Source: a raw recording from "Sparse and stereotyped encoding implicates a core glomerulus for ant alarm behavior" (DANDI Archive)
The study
The authors image odour-evoked calcium signals in the antennal lobe, the brain's first smell centre, of living clonal raider ants (Ooceraea biroi), to ask how alarm pheromones are represented across glomeruli and how alike this is between individuals. Ants received alarm pheromones, general odorants or paraffin oil (negative control).

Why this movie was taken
It is one of many trials, from the unilateral alarm pheromone set. A worker 91-98 days into adulthood (ie1-DsRed, ObirOrco-QF2, 15xQUAS-GCaMP6s) received 12% 4-methyl-3-heptanone, an alarm pheromone, from 2.3 to 7.3 s. GCaMP6s in olfactory sensory neuron axons brightens as calcium rises. Right antennal lobe; up is lateral, right anterior, though the picture may be rotated or mirrored. Two-photon, 0.83 volumes/s, 40 frames, 0 to 47.18 s; 0.385 µm per pixel. Maximum projection of 8 of 33 planes (35-140 µm deep), so depth is lost. Left: fluorescence, dim planes brightened. Right: largest dF/F among planes against the first two volumes, black 0% or less to white +150%; falls are not shown, and movement or depth drift can cause speckle, patches or bright edges. Sideways shifts were corrected; bleaching was not.

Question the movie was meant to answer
Does fluorescence in the antennal lobe change around the odour pulse and, if so, where, when and for how long?

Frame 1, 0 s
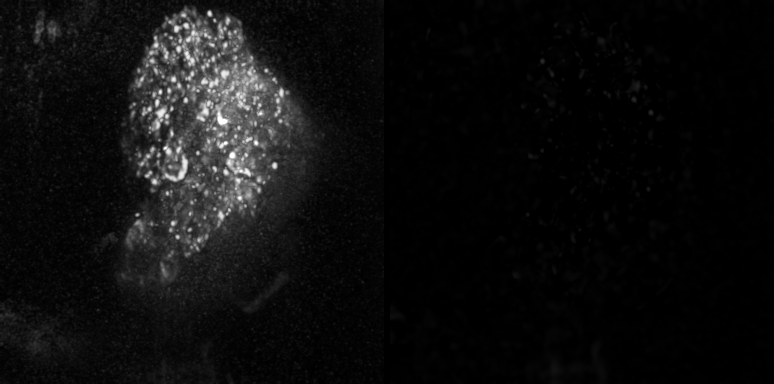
The antennal lobe is at rest here, before the alarm pheromone arrives. Olfactory sensory neurons in the antenna send their axons into this lobe, where axons carrying the same receptor generally converge on one glomerulus and synapse onto projection neurons and local interneurons. Clonal raider ants have roughly 500 glomeruli, an expansion tied to their large odorant receptor family. GCaMP6s is driven from the Orco promoter, so it reports calcium in the axons of the sensory neurons that use these receptors, not in their postsynaptic partners. When odour opens receptor–Orco channels, spikes reach the terminals and calcium enters, so brightening would report sensory input to particular glomeruli. The pulse of 4-methyl-3-heptanone will test whether this danger signal recruits few glomeruli or many.

Resting GCaMP outlines a dense neuropil packed with bright puncta, with a dimmer group of rounded, probably glomerular, profiles at its medial end. The puncta may be axonal swellings or accumulated indicator; their brightness alone does not show activity, since it also depends on how much indicator is present. The dF/F map is nearly black, with only faint specks and no glomerulus-shaped rise, but this volume helps define the baseline, so that is largely expected.

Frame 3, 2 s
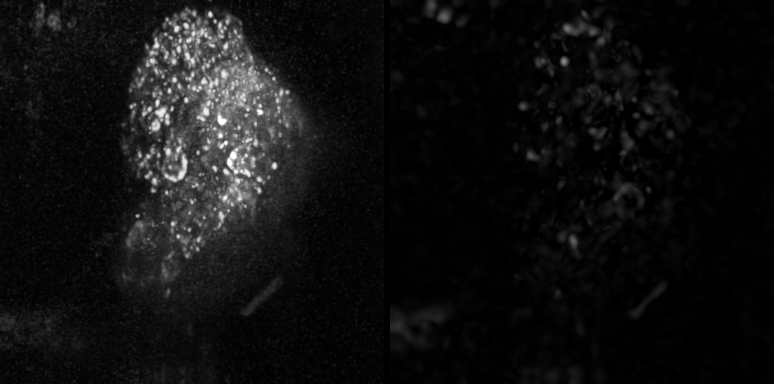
The sensory axons show no convincing odour response yet, although the 4-methyl-3-heptanone valve has only just opened. This volume falls at about the 2.3 s onset, and odour must still reach the antenna, dissolve into the sensillum lymph and bind receptors before spikes load the terminals with calcium, so a weak or absent signal would not be surprising.

Weak dF/F has appeared, but it is scattered over the whole lobe as small spots and one faint ring in the medial half of the main neuropil, and it also marks a rod-like structure and tissue patches outside the lobe. Receptor-specific input should instead fill discrete glomeruli and spare such tissue. The puncta and the rod also change in the raw fluorescence, so the brain has probably shifted slightly in depth, perhaps through muscle contraction or haemolymph pumping. The ring could be a glomerular border moving into focus; early calcium entry there is not excluded, but would have to persist and strengthen. The medial glomeruli remain quiet.

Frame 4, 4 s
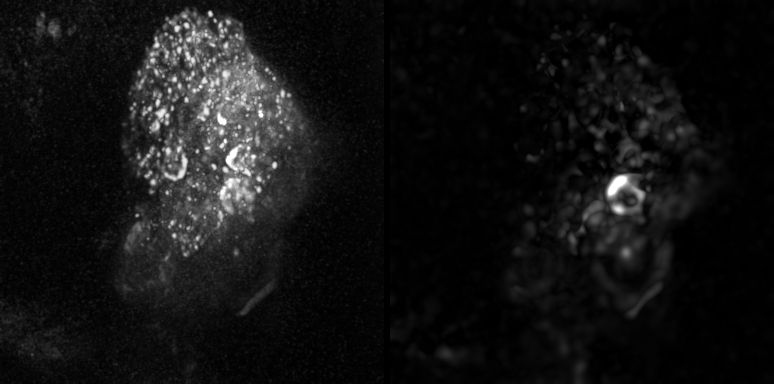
Sensory neurons carrying one receptor type are probably now driving a strong response to 4-methyl-3-heptanone. Less than two seconds after valve opening, a single compact glomerulus about 15 µm across, in the medial half of the main neuropil, has brightened. Part of its rim reaches the +150% ceiling, and its raw fluorescence has risen by about 40%. The surge overlaps the faint ring seen at 2 s, so that ring now looks more like the start of calcium entry than a border drifting into focus. The brain has shifted at the same moment, however, since haze has spread past the lobe's anterior and medial margins. Some of the amplitude may therefore be displaced tissue, although nothing else in the lobe brightens nearly as much.

The rim carries most of the signal while the core is much dimmer. This would fit sensory terminals confined to a glomerulus's outer shell, as described in honeybees, but a depth shift seen in a maximum projection could also draw a ring.

A larger, weak ring with a central spot has appeared further medially, perhaps a second, deeper input; the rod's persistent signal beside it makes movement at least as likely. Elsewhere there is only haze and faint speckle, so strong input is so far sparse.

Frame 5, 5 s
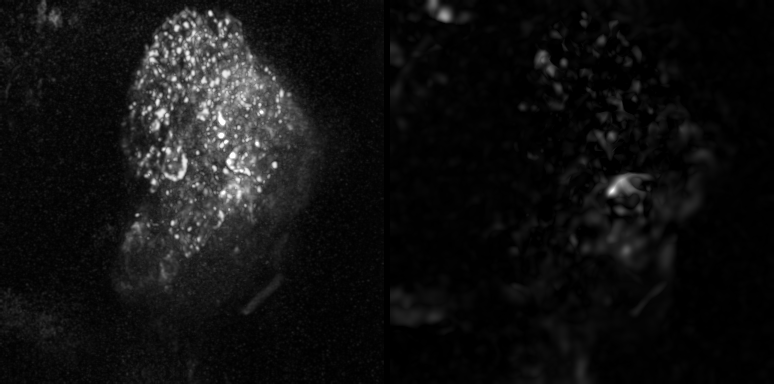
The glomerulus's sensory terminals still carry a calcium signal, but it has roughly halved while 4-methyl-3-heptanone is still flowing. The rim, nearly complete at 4 s, has shrunk to a bright arc on its lateral side, with only faint fragments opposite, and the clump here is also dimmer in the raw fluorescence.

Receptor adaptation, or GABAergic feedback onto the terminals as in *Drosophila* (PMC3226658), could reduce terminal calcium. But a real decline should dim the whole shell fairly evenly, and GCaMP6s is slow to release calcium, so such a lopsided loss within about 1.2 s is more probably partly movement. In support, the rod has shifted, and the haze outside the lobe has thinned on the medial side while staying almost as strong anteriorly. The size of any true decline therefore cannot be read from this volume.

The larger medial ring has broken up, leaving a weak central spot, which weakens the case for a second input. No other glomerulus has joined convincingly, so strong input remains sparse.

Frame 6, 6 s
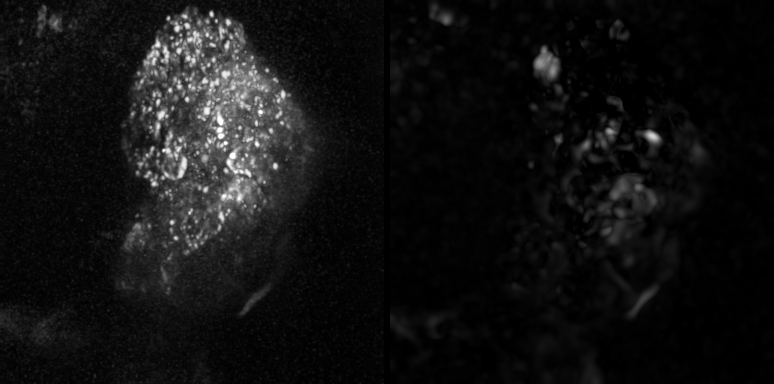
A second site has probably joined the response to 4-methyl-3-heptanone while the first glomerulus's terminals fall to a lower level. The bright lateral arc of the shell drops to less than half its 5 s strength. A rounded profile about 10 µm across now glows beside it, centred about 7 µm further anterior. It lies partly outside the shell of 4 s, so it is better read as a neighbouring glomerulus, or a deeper part of the same one, than as the shell's rim returning. The shell's peak has fallen in two successive volumes, which fits adaptation or presynaptic inhibition, although defocus could also contribute.

The brain has probably shifted in depth again: the rod outside the lobe has moved and shows stronger dF/F, and an oval outline of puncta has emerged in the medial neuropil. A two-lobed patch has grown at the lateral, posterior edge, and a small spot has appeared lateral to the glomerulus. Both could be later sensory input, but neither forms a clear glomerular shell, and moving puncta could produce them. They need to persist before they count against a sparse response.

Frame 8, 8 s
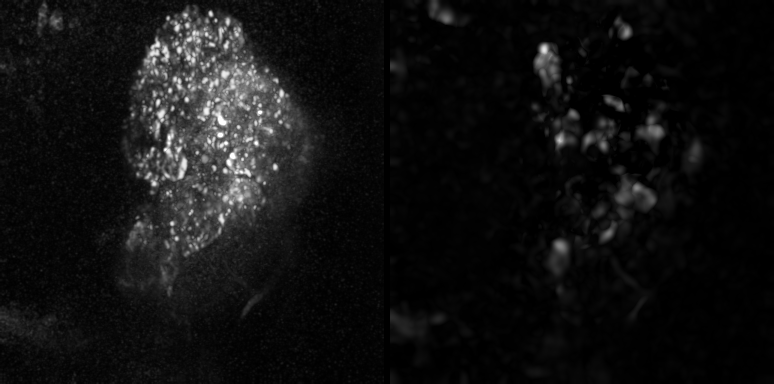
The response has moved within its small territory by about a second after the 4-methyl-3-heptanone valve closed. The lateral rim of the shell that lit at 4 s brightened slightly just before valve closure, then fell to about +11%. Most of the remaining signal lies in the shell's former dim core, which is stronger than at 5 s, and in the rounded profile just anterior to it, which has held near +20 to 24% since 6 s. Lingering odour, slow terminal clearance and GCaMP6s's slow calcium release could all prolong it. A filling core argues against terminals being confined to an outer shell, unless the brain's shift has brought another part of the glomerulus, or its neighbour, into the sampled planes.

Several compact dF/F patches now lie across the middle of the lobe, with another beside the medial glomeruli and a diffuse one at the anterior margin. Some were building earlier, but the one beside the medial glomeruli appears abruptly. They could be weaker or delayed inputs. However, resting puncta have changed shape and the rod has shifted and lost dF/F, so a new depth displacement probably contributes. The spot lateral to the glomerulus faded, then returned broader, favouring movement. The lateral, posterior patch has persisted but lengthened, so it remains a candidate input, or a lasting displacement at the lobe's edge. Strong input still looks sparse; weaker recruitment is unresolved.

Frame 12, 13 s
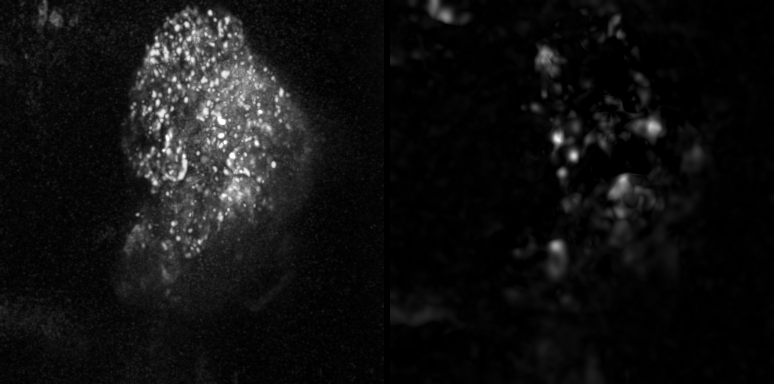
The sensory terminals at the responding site are probably returning toward resting calcium as the alarm pheromone clears. The shell's former core peaks near +50% at about 10 s, then falls to less than half that by 12 to 13 s. The rounded anterior profile declines more gently, from about +23% to +15%, and thins to an arc. Decay over several seconds is compatible with odour leaving the sensilla and GCaMP6s slowly releasing calcium.

The lateral rim of the 4 s shell, already dim, suddenly shows a bright, sharp-edged cap at 13 s. In that same volume the rod blurs in the raw fluorescence and the medial puncta rearrange, so the brain has probably shifted in depth again. Since the cap lies on the glomerulus that responded, it may combine displacement with leftover calcium; it is weak evidence for renewed input, and reaches less than half the 4 s level.

The patches at the posterior and anterior sides of the mid-lobe and beside the medial glomeruli persist while the responding site fades. They could be slower inputs, but lasting displacement is at least as likely. Two compact posterior spots appear abruptly at 12 s, well after odour offset, and look more like displaced puncta than glomeruli. The lateral, posterior patch shrinks with the latest shift, weakening its case as an input.

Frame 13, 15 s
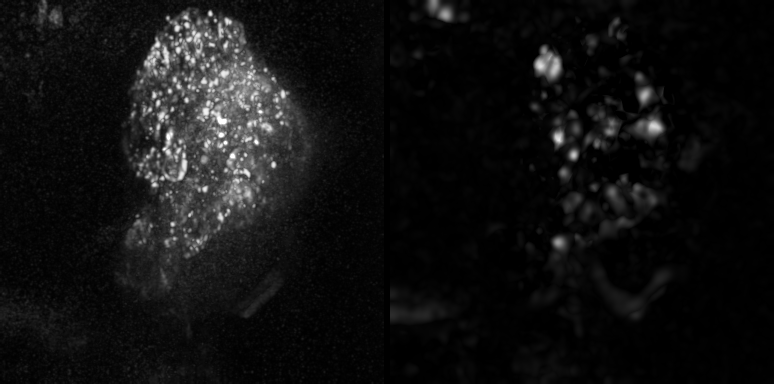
The responding site's sensory terminals are probably approaching resting calcium, about seven seconds after the pheromone valve closed. The shell's former core is down to about +13%. The small rounded profile just anterior to it still surrounds a dark centre at about +15%, and the nearby clump is dimmer in the raw fluorescence. Its steady position since 6 s favours residual calcium in one structure, though a glomerular border held in focus is not excluded.

The bright cap on the shell's lateral rim has collapsed into a dim, elongated patch within about a second, supporting the view that it was mostly displacement rather than renewed input. The brain has moved again: the rod outside the lobe is sharper and a V-shaped dF/F band now surrounds it.

The lateral, posterior patch has regrown into two bright lobes, and an anterior patch has strengthened while its neighbours change little. Such unequal changes late after the odour favour movement over shared slow input, although delayed activity is not excluded. The two posterior spots persist, so a lasting shift of puncta remains likely there.

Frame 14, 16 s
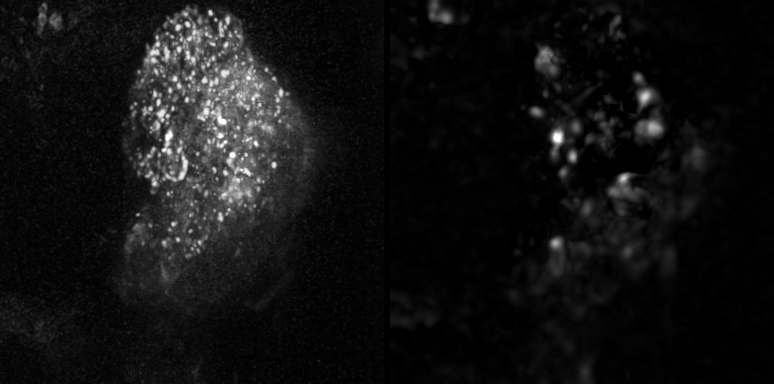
The ant's brain has most likely moved in depth again, and nothing here requires new sensory input about eight seconds after the pheromone valve closed. The sharp rod outside the lobe has nearly vanished from the raw fluorescence within about a second, its V-shaped dF/F band has gone, and a faint haze now extends beyond the lobe's anterior and medial margins.

The small profile anterior to the shell has broken into a faint arc, while the shell's lateral rim has regained a bright, sharp-edged cap. A similar cap appeared with the shift at 13 s and collapsed by 15 s, so its return with another shift fits the glomerulus crossing the focal plane better than its terminals firing again, though a brief late calcium rise cannot be excluded. The haze resembles that at 4 s, yet the same rim now gains only about a third as much. Displacement of this kind therefore probably explains only part of the 4 s surge.

The lateral, posterior patch has dimmed while one of the two posterior spots has brightened. These opposing changes again favour displacement over shared slow input. The anterior patches and the spot beside the medial glomeruli persist, but their cause remains unresolved.

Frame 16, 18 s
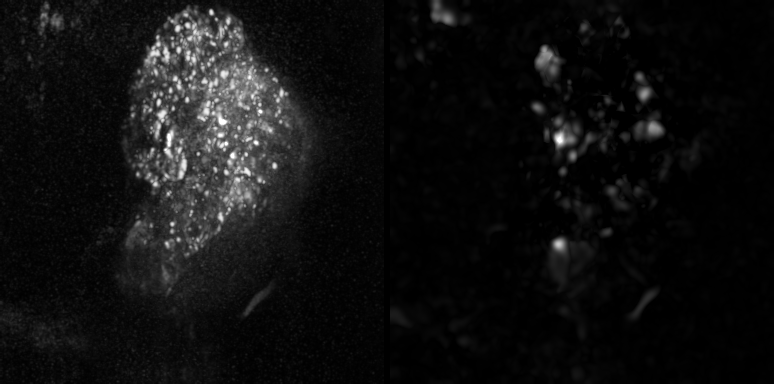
The responding site's sensory terminals are probably at or near resting calcium about eleven seconds after the pheromone valve closed: no coherent shell remains, and the profile just anterior to it, which had faded steadily since 10 s, is down to a few per cent. The bright cap on the shell's lateral rim vanishes within about 1.2 s, just as the haze around the lobe clears and the rod outside it starts to reappear, becoming sharp by 18 s. Loss of the cap as the tissue shifts back supports displacement rather than renewed firing.

The anterior patches, the main posterior spot and the spot beside the medial glomeruli survive both the rod's loss and its return. Brief depth jumps alone therefore explain them poorly; lasting drift since baseline or slow calcium elevation could each do so. A fainter patch between the anterior and posterior ones has instead dropped by about half since 16 s, so it remains a possible weak input. The brightest posterior spot has spread into a cluster, and faint rounded profiles have emerged around the medial spot, though these are probably glomerular borders coming into focus. The lateral, posterior patch has partly recovered from its dip at 16 s, again more like movement than odour input.

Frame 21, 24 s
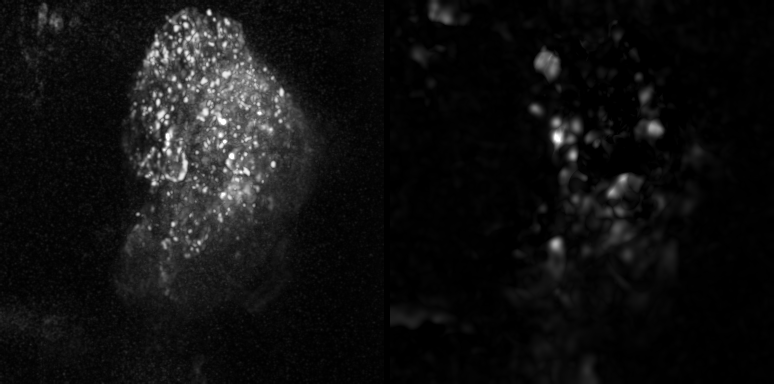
The responding glomerulus's sensory terminals probably stay near resting calcium, as no coherent shell returns for most of this interval. A curved patch then appears abruptly on the shell's lateral rim at 24 s, nearly 17 s after the pheromone valve closed. In that volume the rod outside the lobe has vanished, the medial glomeruli are blurred and haze spreads past the lobe's anterior and medial margins, as when the cap appeared at 16 s. The patch is also as strong as the caps at 13 and 16 s. Fading odour calcium should have left it weaker, so displacement is the likelier cause. The rod also blurred at 21 and 23 s without such a patch, so only the larger shift may bring this rim into view; a spontaneous calcium rise is not excluded.

The posterior cluster strengthens until about 22 s, then shrinks into separate, puncta-sized spots, whereas the anterior and lateral, posterior patches change little. Such long persistence without a shared decay fits lasting drift better than fading odour input, although slow local calcium elevation remains possible.

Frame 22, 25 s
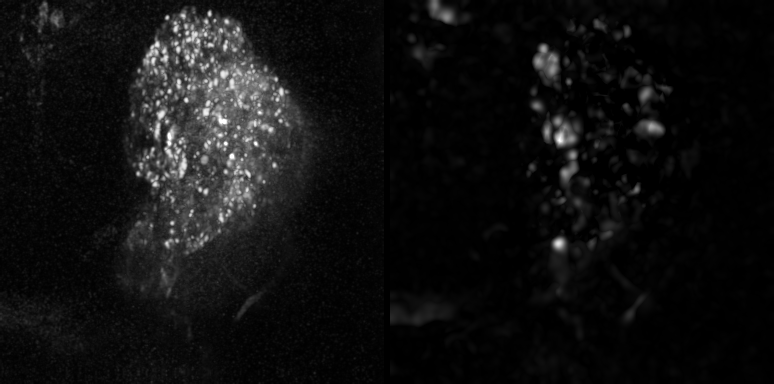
The responding glomerulus's sensory terminals most likely remain near resting calcium, about 18 s after the pheromone valve closed, and the curved patch on the glomerulus's lateral rim at 24 s now looks like displaced tissue rather than a new calcium rise. It has gone within one volume, leaving only small fragments, as the haze around the lobe clears and the rod outside it returns sharply. The signal at the shell's core and anterior neighbour took several seconds to fade after the odour. A spontaneous burst would have to end, and GCaMP6s to release its calcium, unusually fast to explain this loss, so the case for one weakens.

The brain has not returned exactly to its baseline position, since fine speckle now covers the lobe and the rod itself shows dF/F. The posterior cluster has regrouped into a broken ring with a dark centre, but such abrupt regrouping during a shift fits rearranged puncta better than a recruited glomerulus. The anterior patches and the spot beside the medial glomeruli survive this shift too, leaving lasting drift or slow local calcium elevation unresolved.

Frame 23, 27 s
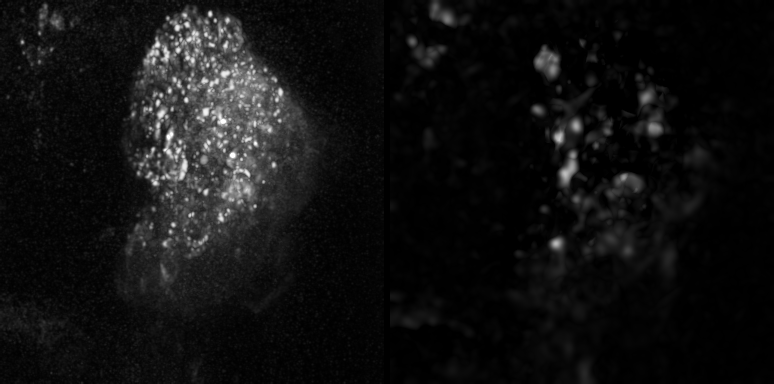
The ant's brain has probably shifted in depth again, and the responding glomerulus's sensory terminals give no clear sign of renewed input about 19 s after the pheromone valve closed. The curved patch has returned along the lateral, anterior rim of the shell that lit at 4 s, with a small bright edge, and a clump with a bright arc appears there in the raw fluorescence. In the same interval the rod outside the lobe nearly vanishes and haze spreads past the anterior and medial margins, as at 16 and 24 s. This repeated pairing strengthens the case for one glomerulus moving in and out of focus, perhaps through muscle contraction, although a calcium rise that itself accompanies movement is not excluded.

The posterior cluster's broken ring has split into two compact spots, further weakening it as a recruited glomerulus. Just medial to it, an elongated patch beside a ring-shaped clump has tripled since 24 s, to about +60%. So late after the odour, this is spontaneous calcium entry or moving puncta rather than a direct response. The anterior patches narrow, while the lateral, posterior patch and the spot beside the medial glomeruli persist, so lasting drift and slow calcium elevation remain unresolved there.

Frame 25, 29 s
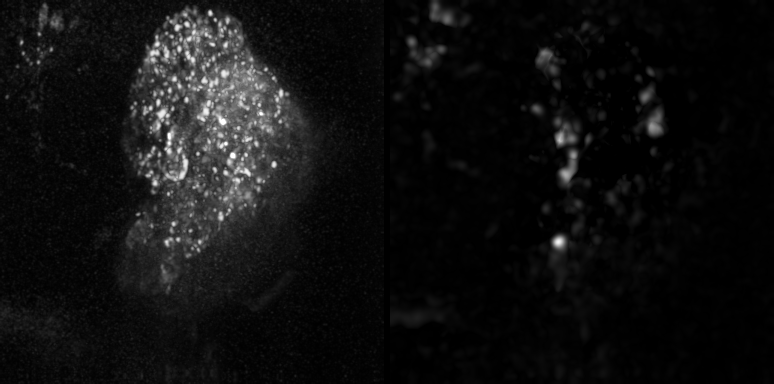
The responding glomerulus's sensory terminals most likely remain at rest about 22 s after the pheromone valve closed. The curved patch on its lateral, anterior rim collapses to a small fragment by 28 s and faint specks by 29 s, as the haze clears and the rod outside the lobe begins to return. This is the same rapid reversal as at 25 s, much faster than the odour-evoked signal faded, so the patch again behaves like tissue carried through focus rather than terminals firing and recovering.

The spot beside the medial glomeruli brightens while the lateral, posterior patch shrinks and dims, and the posterior cluster's two spots regroup into a mottled clump. Rounded medial profiles also become clearer in the raw fluorescence, so the spot's gain may be a punctum moving into focus; slow local calcium elevation is not excluded. The anterior patches persist without a shared decay, so their cause stays unresolved. The shell at 4 s, with the core and anterior profile that outlasted it, remains the only convincing odour response.

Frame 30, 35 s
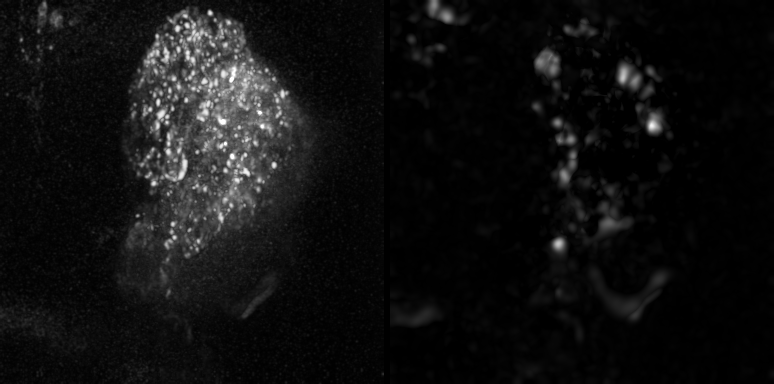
The responding glomerulus's sensory terminals most likely remain at rest about 28 s after the pheromone valve closed, since no coherent shell returns. A short streak does flash on the shell's lateral rim at 33 s, but it is gone a volume later, as the earlier caps were. The main change is a new two-part patch near the lobe's lateral, anterior edge. It appears by 31 s, strengthens over the next two or three seconds and lasts to 35 s, without the quick reversal of the earlier curved patch. Local spontaneous calcium entry could build this gradually, but nearby puncta also brighten and rearrange in the raw fluorescence, so slow drift is at least as likely. Its onset some 24 s after odour offset makes a direct odour response improbable.

Toward the medial glomeruli, a faint rounded patch comes and goes between volumes, then gives way to a band at 35 s. In that same volume the rod sharpens and the V-shaped dF/F around it returns, as at 15 s, pointing to another shift of the brain. The lateral, posterior patch regrows with this shift, again more like movement than input. The older anterior, posterior and medial spots persist, their cause still unresolved.

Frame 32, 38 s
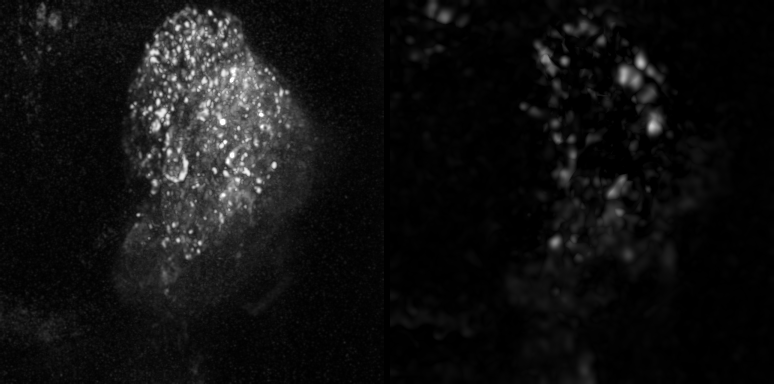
The responding glomerulus's sensory terminals most likely remain at rest about 30 s after the pheromone valve closed, while the ant's brain shifts in depth again. The rod outside the lobe dims and its V-shaped band vanishes by 36 s. By 38 s the rod is nearly gone and haze extends past the anterior and medial margins, as at 16, 24 and 27 s. A clump with a bright arc reappears in the raw fluorescence, and a short dF/F streak lies with it on the lateral rim of the shell that lit at 4 s. It reaches about the level of the caps at 13 to 27 s and no full shell forms. This again fits the glomerulus moving through focus rather than renewed input.

The band nearer the medial glomeruli gives way to a rounded patch at 36 s, which has weakened by 38 s, too unstable for one activated glomerulus. The lateral, posterior patch fragments as the rod dims, further weakening it as an input. The two-part lateral, anterior patch persists and gains neighbouring spots, so drift or slow spontaneous calcium entry remains possible there.

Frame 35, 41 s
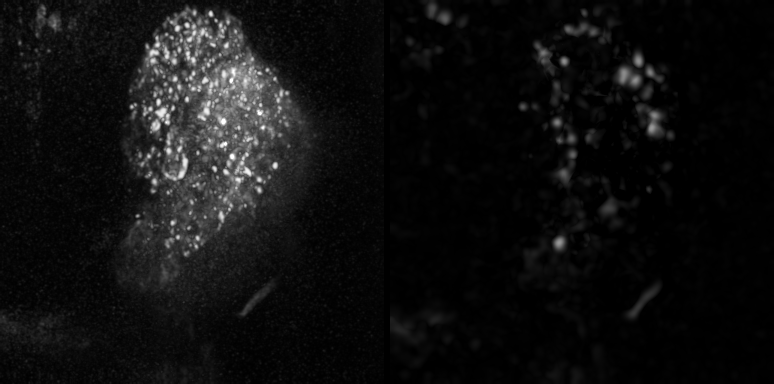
The responding glomerulus's sensory terminals most likely remain at rest about 34 s after the pheromone valve closed, while the ant's brain rocks between depths. The short streak on the lateral rim of the 4 s shell disappears at 39 s, returns in nearly the same shape at 40 s and is gone again at 41 s. It comes with haze and faint rounded outlines around the medial lobe, and the spot beside the medial glomeruli is dimmer whenever the streak is present. Such opposite, volume-by-volume switching is much faster than the odour-evoked signal faded, so the same glomerular rim is probably crossing the focal plane, perhaps through muscle contraction. The rod stays fairly sharp at 40 s, however, so this is not an exact repeat of the 38 s shift, and brief spontaneous firing is not fully excluded.

The lateral, posterior patch rounds into one compact blob at 40 s, then breaks up by 41 s, again like displaced tissue. The two-part lateral, anterior patch barely changes through these reversals, so brief jumps do not explain it; lasting drift or slow local calcium elevation remains possible.

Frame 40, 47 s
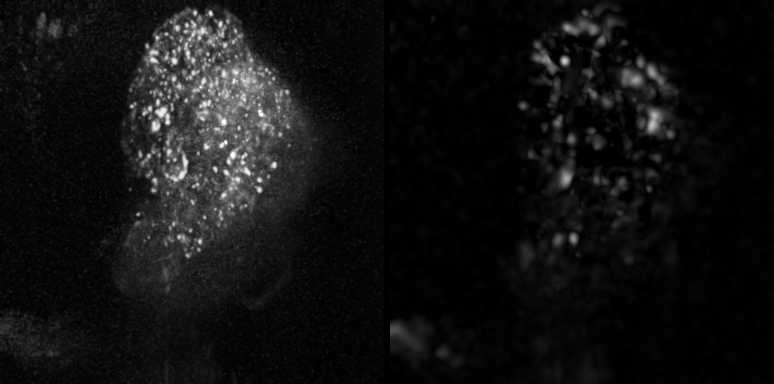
The responding glomerulus's sensory terminals most likely stay at rest to the end of the recording, about 40 s after the pheromone valve closed, as no coherent shell returns. One compact spot beside the ring-shaped clump in the posterior neuropil builds over several volumes, peaks near 46 s, then softens. Slow spontaneous calcium entry could do this, but so could a punctum drifting into focus.

The rod outside the lobe stays sharp until 45 s, dims, then blurs at 47 s as speckle and dF/F outside the lobe increase, so the brain has probably shifted in depth again. The spot beside the medial glomeruli splits into two puncta-sized spots at 45 s and again with this shift, weakening it as an input. The anterior patches persist, their cause unresolved.

In these planes, then, the alarm pheromone evoked one convincing site of response. A glomerular shell was brightest at 4 s, and signal in its core and in a profile just anterior to it faded by about 15 to 18 s. Whether that is one glomerulus or two neighbours is open. Such sparseness agrees with other clonal raider ants, in which old workers had a median of two glomeruli responding to a stronger dose of this ketone (PMC11265976). Movement could hide weaker inputs, and glomeruli in unseen planes remain untested.

